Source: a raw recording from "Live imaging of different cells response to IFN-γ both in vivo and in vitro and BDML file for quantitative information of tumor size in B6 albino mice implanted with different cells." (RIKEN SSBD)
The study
Mouse tumour lines carry an interferon sensing probe. GAS or ISRE response elements drive an mCherry-Akaluc fusion; a constitutive PGK promoter drives nuclear Turquoise-GL, not shown here. Tumour-bearing mice were imaged for Akaluc bioluminescence.

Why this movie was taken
It is one session of a B16F10 melanoma cohort imaged on successive days (days 3 to 7 listed), here 7 days after subcutaneous implantation, to compare reporters and parental with Ifngr1-/- (IFN-γ receptor knockout) tumour cells. The knockout is in the implanted cells, not the hosts. Anaesthetised B6 albino mice lie in two rows: upper parental, lower Ifngr1-/-; GAS left and ISRE right in each row (sides inferred, probably three mice each). Left panel: lit reference image, in which strong luminescence can show. Right panel: luminescence of the same field, black-red-yellow-white, square-root scale, baseline-subtracted, lightly smoothed, fixed contrast. 111 frames, 30 s apart, 0 to 55.2 min; frames 11-20 are black filler for a pause (4.5 to 10.2 min). AkaLumine-HCl was injected intraperitoneally at about 5 min, inferred to be during the pause; exact times per mouse are unknown. Light needs substrate; brightness also depends on tumour size and depth. Nominally 500 µm per pixel, unverified.

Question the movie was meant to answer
Where and when is luminescence detected in each mouse, and does it differ between rows or sides?

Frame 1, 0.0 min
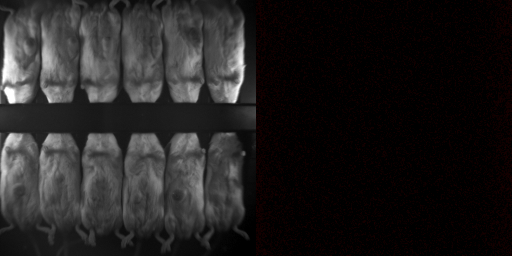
Twelve anaesthetised mice carry subcutaneous B16F10 melanomas whose cells report the interferon signalling they receive. Host T and NK cells are the usual sources of IFN-γ in tumours. When it binds IFNGR on a melanoma cell, JAK1 and JAK2 phosphorylate STAT1, and STAT1 dimers drive GAS elements. ISRE elements answer mainly to the STAT1-STAT2-IRF9 complex formed under type I interferon, though IFN-γ can also raise ISRE activity, partly through IRF1. Either element here drives mCherry-Akaluc, so the enzyme accumulates over hours and records recent signalling. The host mice can still make IFN-γ, but the Ifngr1-/- tumour cells of the lower row cannot sense it. Loss of GAS light there would point to IFN-γ acting directly on tumour cells, whereas remaining ISRE light could reflect type I interferon.

For now the system lacks fuel. Akaluc needs AkaLumine, along with ATP and oxygen, to emit its red to near-infrared light, and no substrate has yet been given. Accordingly, no mouse emits above the faint, scattered noise, so this darkness says nothing about interferon activity. Several animals in both rows bear a dark patch on the trunk, probably pigmented melanoma showing against albino skin, although the reference image alone cannot prove it.

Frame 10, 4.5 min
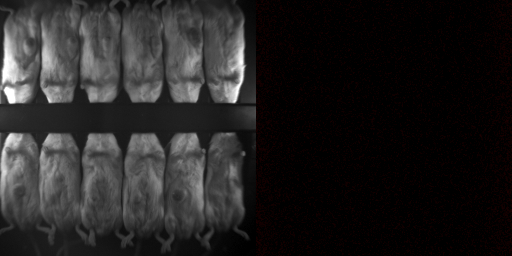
The reporter system did not visibly change over these 4.5 minutes. None of the twelve mice develops a luminescent focus, in either the parental or the Ifngr1-/- row, and only scattered noise remains. The tumours may already hold Akaluc made during earlier interferon signalling, but without AkaLumine the enzyme cannot reveal it, and a few minutes is too short for new transcription and translation to alter its amount much.

This gives a starting point for the injection, which probably comes in the pause that follows. Substrate left from earlier imaging days, if these animals were dosed then, produces no rising signal here, although baseline subtraction could hide a weak, steady glow. The animals keep their positions under anaesthesia, so light appearing later can be assigned to individual mice and compared with the dark trunk patches.

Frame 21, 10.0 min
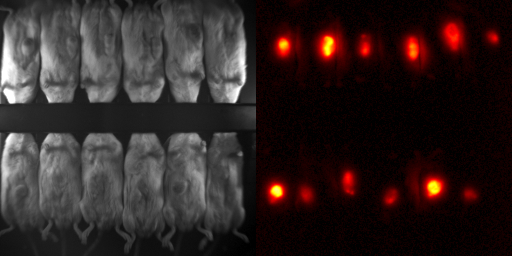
AkaLumine has reached the tumours, and Akaluc already stored in the melanoma cells is now burning it with ATP and oxygen. All twelve mice went from dark to one main focus each across the pause, far too fast for new interferon-driven expression, so the substrate, probably injected intraperitoneally and carried by blood, is revealing earlier reporter activity. Several foci sit on the dark trunk patches, supporting their reading as melanomas. The weak glow on flanks beside bright tumours is probably light scattered off neighbouring mice.

Parental tumours appear brighter on the whole, but the Ifngr1-/- row is not dark: its first and fifth mice are among the brightest. The first lies on the inferred GAS side, so direct IFN-γ sensing cannot explain its light; basal promoter activity, type I interferon or other STAT-activating cytokines could. Tumour size and uneven early delivery also confound ranking. The large fifth parental tumour is dimmer at its centre, perhaps from melanin absorption or poor perfusion. A few mice moved slightly across the pause, presumably during handling, but by far less than a body width, so each focus can still be assigned to its animal.

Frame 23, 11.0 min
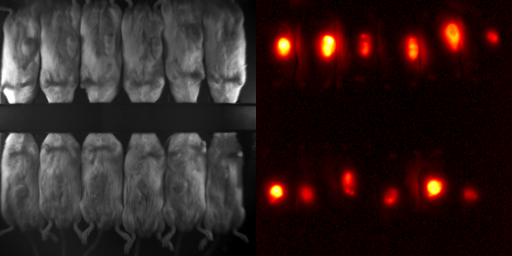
AkaLumine is still building up in all twelve mice, so stored Akaluc works faster in every tumour within this one minute. The first and fifth parental tumours more than double, the second and sixth gain well over half, the third about half and the fourth about a fifth. The Ifngr1-/- row rises too: its second, fourth and sixth tumours gain roughly 60%, the third and fifth about a third, and the first, already close to its ceiling, only about 15%. The first parental tumour's jump falls almost wholly between 10.5 and 11.0 min and involves the whole tumour at once, as a sudden improvement in substrate or oxygen supply would produce. One minute is too short for new interferon-driven enzyme, so supply is the likelier limit, through injection order, peritoneal absorption or tumour blood flow.

The ranking is therefore not settled, and part of the growing parental lead may be delivery rather than more reporter. In the fifth parental tumour the centre remains dimmer than its rim, at roughly 70% of it, as both brighten. The glow on flanks beside the first and second parental tumours strengthens with them, supporting scattered light rather than reporter expression there.

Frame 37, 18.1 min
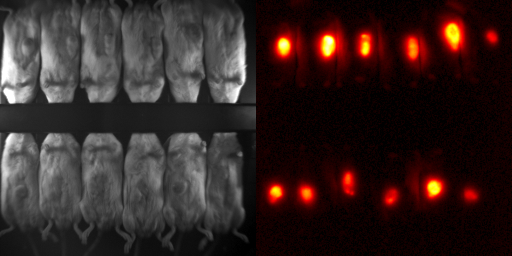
The tumours are moving apart in time, because AkaLumine supply is still rising in some mice and probably already falling in others. The third parental tumour roughly triples, its head-side and tail-side parts rising together with the head-side part brighter. The fifth parental tumour gains by about half, and the second Ifngr1-/- tumour nearly triples. The fourth parental tumour instead peaks near 13.5 min and then fades, the second crests near 14.6 min, and the first Ifngr1-/- tumour loses over a third. The third and fifth Ifngr1-/- tumours crest near 14 and 12 min and then fade. Seven minutes is too short for promoter-driven Akaluc to change much. Staggered injection, uneven peritoneal absorption and substrate clearance are likelier causes, although falling oxygen or product inhibition of Akaluc could contribute to the declines.

The first and second Ifngr1-/- tumours, both on the inferred GAS side, are now much closer in brightness, so their early gap was at least partly kinetic. As delivery catches up, all three parental tumours on that side come to outshine all three knockout tumours there, from about 15.6 min. Each mouse's peak or full time course is a fairer comparison than one moment. The fifth parental tumour's core brightens but still trails its rim, leaving melanin and poor perfusion both possible.

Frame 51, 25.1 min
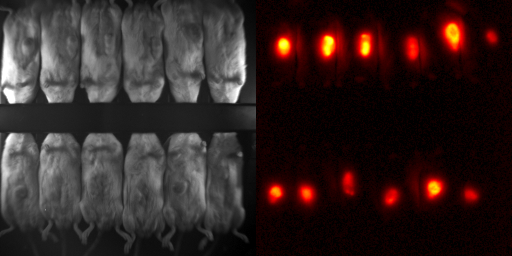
Akaluc light is now falling in most tumours, probably because the first wave of AkaLumine is clearing from blood and tissue. The fourth parental and third Ifngr1-/- tumours lose nearly half their light, the second parental more than a third, and the first and fifth parental and first and fifth Ifngr1-/- tumours roughly a quarter to a third. The third parental tumour is not simply still filling: it sags by about a fifth until 23.6 min, then rebounds past its earlier level by 25.1 min. The fourth Ifngr1-/- tumour likewise dips and returns, while the sixth barely changes. Supply therefore varies between mice and can reverse within minutes. Fading this fast need not mean less interferon signalling; lower ATP or oxygen, or product inhibition, could also contribute.

The second Ifngr1-/- tumour peaks near 21.6 min and briefly outshines the first before both end close together, and all six tumours in that row still emit. Light without tumour IFNGR therefore persists on both inferred reporter sides, which keeps basal activity or other cytokines in play. The weak glow beside the fifth Ifngr1-/- tumour declines along with it, again favouring scattered light over separate reporter cells.

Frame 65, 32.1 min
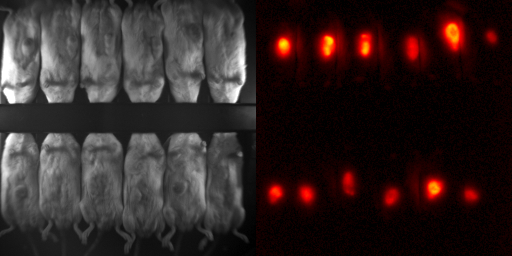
Most tumours now lose Akaluc light steadily, as expected if AkaLumine is clearing; the first and second parental and the first and second Ifngr1-/- tumours lose a third or more, the fifth parental about a fifth. The third parental tumour behaves differently. Its light surges to a peak near 26 min, more than twice its level at 23.6 min, then falls to about a quarter of that peak by 30 min, with the steepest drop between 28 and 29 min, and partly recovers by 32.1 min. Both parts of the tumour swing together, and the neighbouring tumours do not share it. Smooth substrate clearance, enzyme turnover or a change in interferon signalling cannot easily explain this. A temporary change in blood flow is a likelier cause, altering oxygen and substrate supply together: in a luciferase xenograft, a tourniquet dimmed the tumour within 2 min and release made it brighter than before (PMC3723249). Because the whole tumour is involved, a shared feeding vessel or that mouse's breathing or circulation under anaesthesia fits better than patchy flow.

The fifth parental tumour's core keeps about the same fraction of its rim's brightness as both fade. A fixed shadow from melanin or a lasting lack of reporter cells fits that more easily than slow filling, without proving it. All six Ifngr1-/- tumours still emit.

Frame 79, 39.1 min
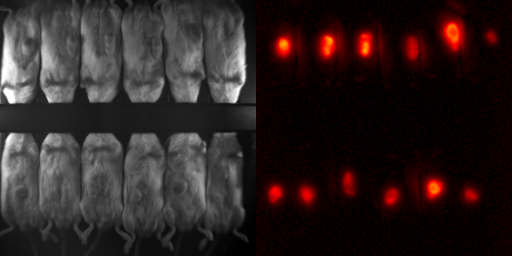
Most tumours are in a shared decline, probably because AkaLumine is clearing while the stock of Akaluc barely changes. Five of the six parental tumours lose about a quarter to a third of their light, and so do most Ifngr1-/- tumours; only the fourth knockout tumour ends where it began. The third parental tumour holds near its partly recovered level and does not repeat its sharp swing. Two other tumours flare briefly instead: the first parental near 34.6 min by about a fifth, and the first Ifngr1-/- near 35 min by about two thirds, each sinking back within a few minutes. Short swings in blood flow or physiology are therefore probably not confined to one mouse or one genotype.

The order of brightness is now fairly stable. Across whole rows, IFNGR loss does not cleanly separate raw light, because the fifth Ifngr1-/- tumour stays bright and the sixth parental tumour is the dimmest of all. On the inferred GAS side alone, however, all three parental tumours stay brighter than all three knockout tumours. That is the direction expected if tumour cells sense IFN-γ directly, but without a correction for tumour size, depth and pigment, the responses cannot be ranked.

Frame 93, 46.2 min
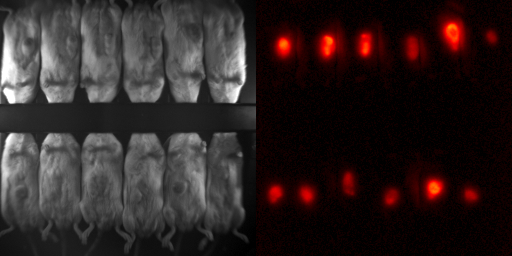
The third parental tumour is again gaining and losing Akaluc output within minutes, probably because its blood flow fluctuates and carries oxygen and AkaLumine with it. It roughly doubles from about 40 min to a peak near 44 min, then falls well below its 39.1 min level by 46.2 min. Its head-side and tail-side parts rise and fall together, and the glow on the adjacent flank follows, as scattered light would. This is a second surge, some 18 min after the first, so recurrent fluctuation is likelier than a single disturbance. In mouse tumours under laser Doppler, most microregions change red cell flux at least twofold within an hour (PMC2033835). In a human melanoma xenograft, however, oxygen in different regions usually fluctuated independently (PMC2394245), so a swing shared by the whole tumour points toward a feeding vessel or that mouse's breathing or circulation; the movie cannot separate these. New interferon-driven enzyme could not appear and vanish this fast.

The other parental tumours hold or fade modestly, and most Ifngr1-/- tumours dim gently, the fourth by nearly half, consistent with substrate clearance. The fifth knockout tumour remains that row's brightest, so the rows still overlap.

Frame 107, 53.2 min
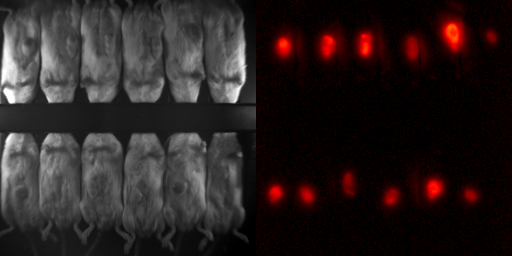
Two bright melanomas lose Akaluc output clearly. The second parental tumour drops by about a third between 47 and 49 min, all its parts in proportion, then stays lower. The fifth Ifngr1-/- tumour falls by about a fifth near 47 min and fades further afterwards, and the glow beside it weakens too, as scattered light should. AkaLumine clearance probably underlies the gradual loss, but these steps suggest a fall in blood supply, and so in oxygen or substrate, to the whole tumour. Minute-scale swings also appear elsewhere: the fifth parental tumour dims by about a quarter near 50 min and recovers by 53 min, the fourth dips and partly recovers over the same minutes, and the third dims slightly and regains its light. The first parental and sixth Ifngr1-/- tumours lose roughly a quarter, while the fourth Ifngr1-/- tumour wavers without a lasting gain.

The fifth knockout tumour's lead over its row narrows, yet all six knockout tumours still emit and the rows still overlap. Signal without tumour IFNGR is therefore persistent, but late light reports supply as well as earlier reporter expression, so it cannot by itself rank interferon responses.

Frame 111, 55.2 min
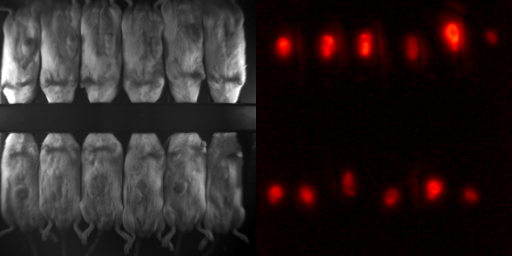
The melanomas change little in Akaluc output over these last two minutes, and where they do change they mostly continue to fade. The first parental and first and fifth Ifngr1-/- tumours lose roughly a tenth to a fifth, and the small, wavering fourth Ifngr1-/- tumour about a quarter; most other tumours stay close to the flicker between neighbouring frames. Enzyme stock is therefore probably steady while AkaLumine supply goes on falling slowly. The second parental tumour stays at its lowered level, without the rebound the third parental tumour showed after its first dip, so its earlier step could be a lasting fall in local blood supply, though two minutes cannot settle that.

The session ends with one main focus in each of the twelve mice. The fifth parental tumour is the brightest and keeps its dim core, while the sixth parental is the dimmest, and all six Ifngr1-/- tumours still emit on both inferred reporter sides. Direct IFN-γ sensing by tumour cells is therefore not required for detectable light. Whether it adds to the brighter parental signals, which on the inferred GAS side exceed every knockout tumour, would need correction for tumour size, depth, pigment and substrate delivery.

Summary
B16F10 melanoma cells receive interferon from the host, activate STAT complexes and drive Akaluc from GAS or ISRE elements. The enzyme builds up over hours and emits only when AkaLumine, ATP and oxygen reach it. From 0 to 4.5 min, no mouse shows a luminescent focus. By 10.0 min, after the pause, all twelve do, so newly arrived substrate is revealing enzyme made earlier. All twelve brighten further by 11 min, then supply runs out of step: the first Ifngr1-/- tumour peaks near 11 min, the fourth parental near 13.5 min, the fifth parental near 17.6 min and the second Ifngr1-/- near 21.6 min. Most tumours then fade, probably as AkaLumine clears. The third parental tumour surges near 26 min, falls to about a quarter of that by 30 min and surges again near 44 min, while the second steps down by a third at 47 to 49 min, probably through changes in blood flow or physiology. All twelve still emit at 55.2 min.

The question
The movie answers where and when clearly, but the comparison only partly. Each mouse has one main focus, often on a dark patch that is probably melanoma. Light is absent at 4.5 min and present at 10.0 min; its exact onset is lost in the pause. Summed over the session, the parental row emits about 2.3 times the light of the Ifngr1-/- row, about 3.2 times on the inferred GAS side and 1.6 times on the ISRE side. On the GAS side all three parental tumours outshine all three knockouts from 15.6 min onward; the rows overlap because the fifth knockout tumour is bright and the fourth and sixth parental tumours are dim. In the sessions from days 3 to 5 the rows emit about equally, and by day 6 the parental row is only slightly ahead, so the gap is mainly a day 7 feature. That fits late IFN-γ sensing, but also faster parental growth. Neither inferred side is consistently brighter in both rows. Direct IFN-γ sensing is not required for detectable light. Whether it adds light is unresolved without tumour size, depth, pigment and substrate corrections, and sides and group sizes are inferred.

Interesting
1. The third parental tumour's output swings severalfold within minutes, out of step with its neighbours and with both its parts together. The first Ifngr1-/- and fifth parental tumours show smaller swings. Cutting and restoring blood flow changes tumour luciferase light within 2 min (PMC3723249), so perfusion through a feeding vessel, or that animal's breathing or circulation, could do it. I am confident of the swings, but not of the cause. Imaging luminescence alongside Doppler or photoacoustic oxygenation, with breathing and heart rate recorded, would test it.

2. The fifth parental tumour keeps a dim core, usually near 70% of its rim, through rise and decline. So constant a fraction favours a fixed cause such as melanin absorption, necrosis or low reporter expression over slow filling, though chronic hypoxia remains possible. Sections stained for melanin, pimonidazole, CD31 and mCherry would separate them, as would an amelanotic line.

3. Ifngr1-/- tumours emit on both inferred reporter sides. Basal promoter activity, type I interferon or other STAT-activating cytokines could drive this; I am sure of the light and unsure of the source. AkaLumine alone can glow over the liver of mice without Akaluc (PMC8803776), but these foci are compact and several sit on tumour patches. Reporters with mutated elements, IFNAR1 blockade and Ifngr1/Ifnar1 double-knockout tumours would test it, using whole time courses normalised to the constitutive nuclear Turquoise-GL measured in excised tumours.

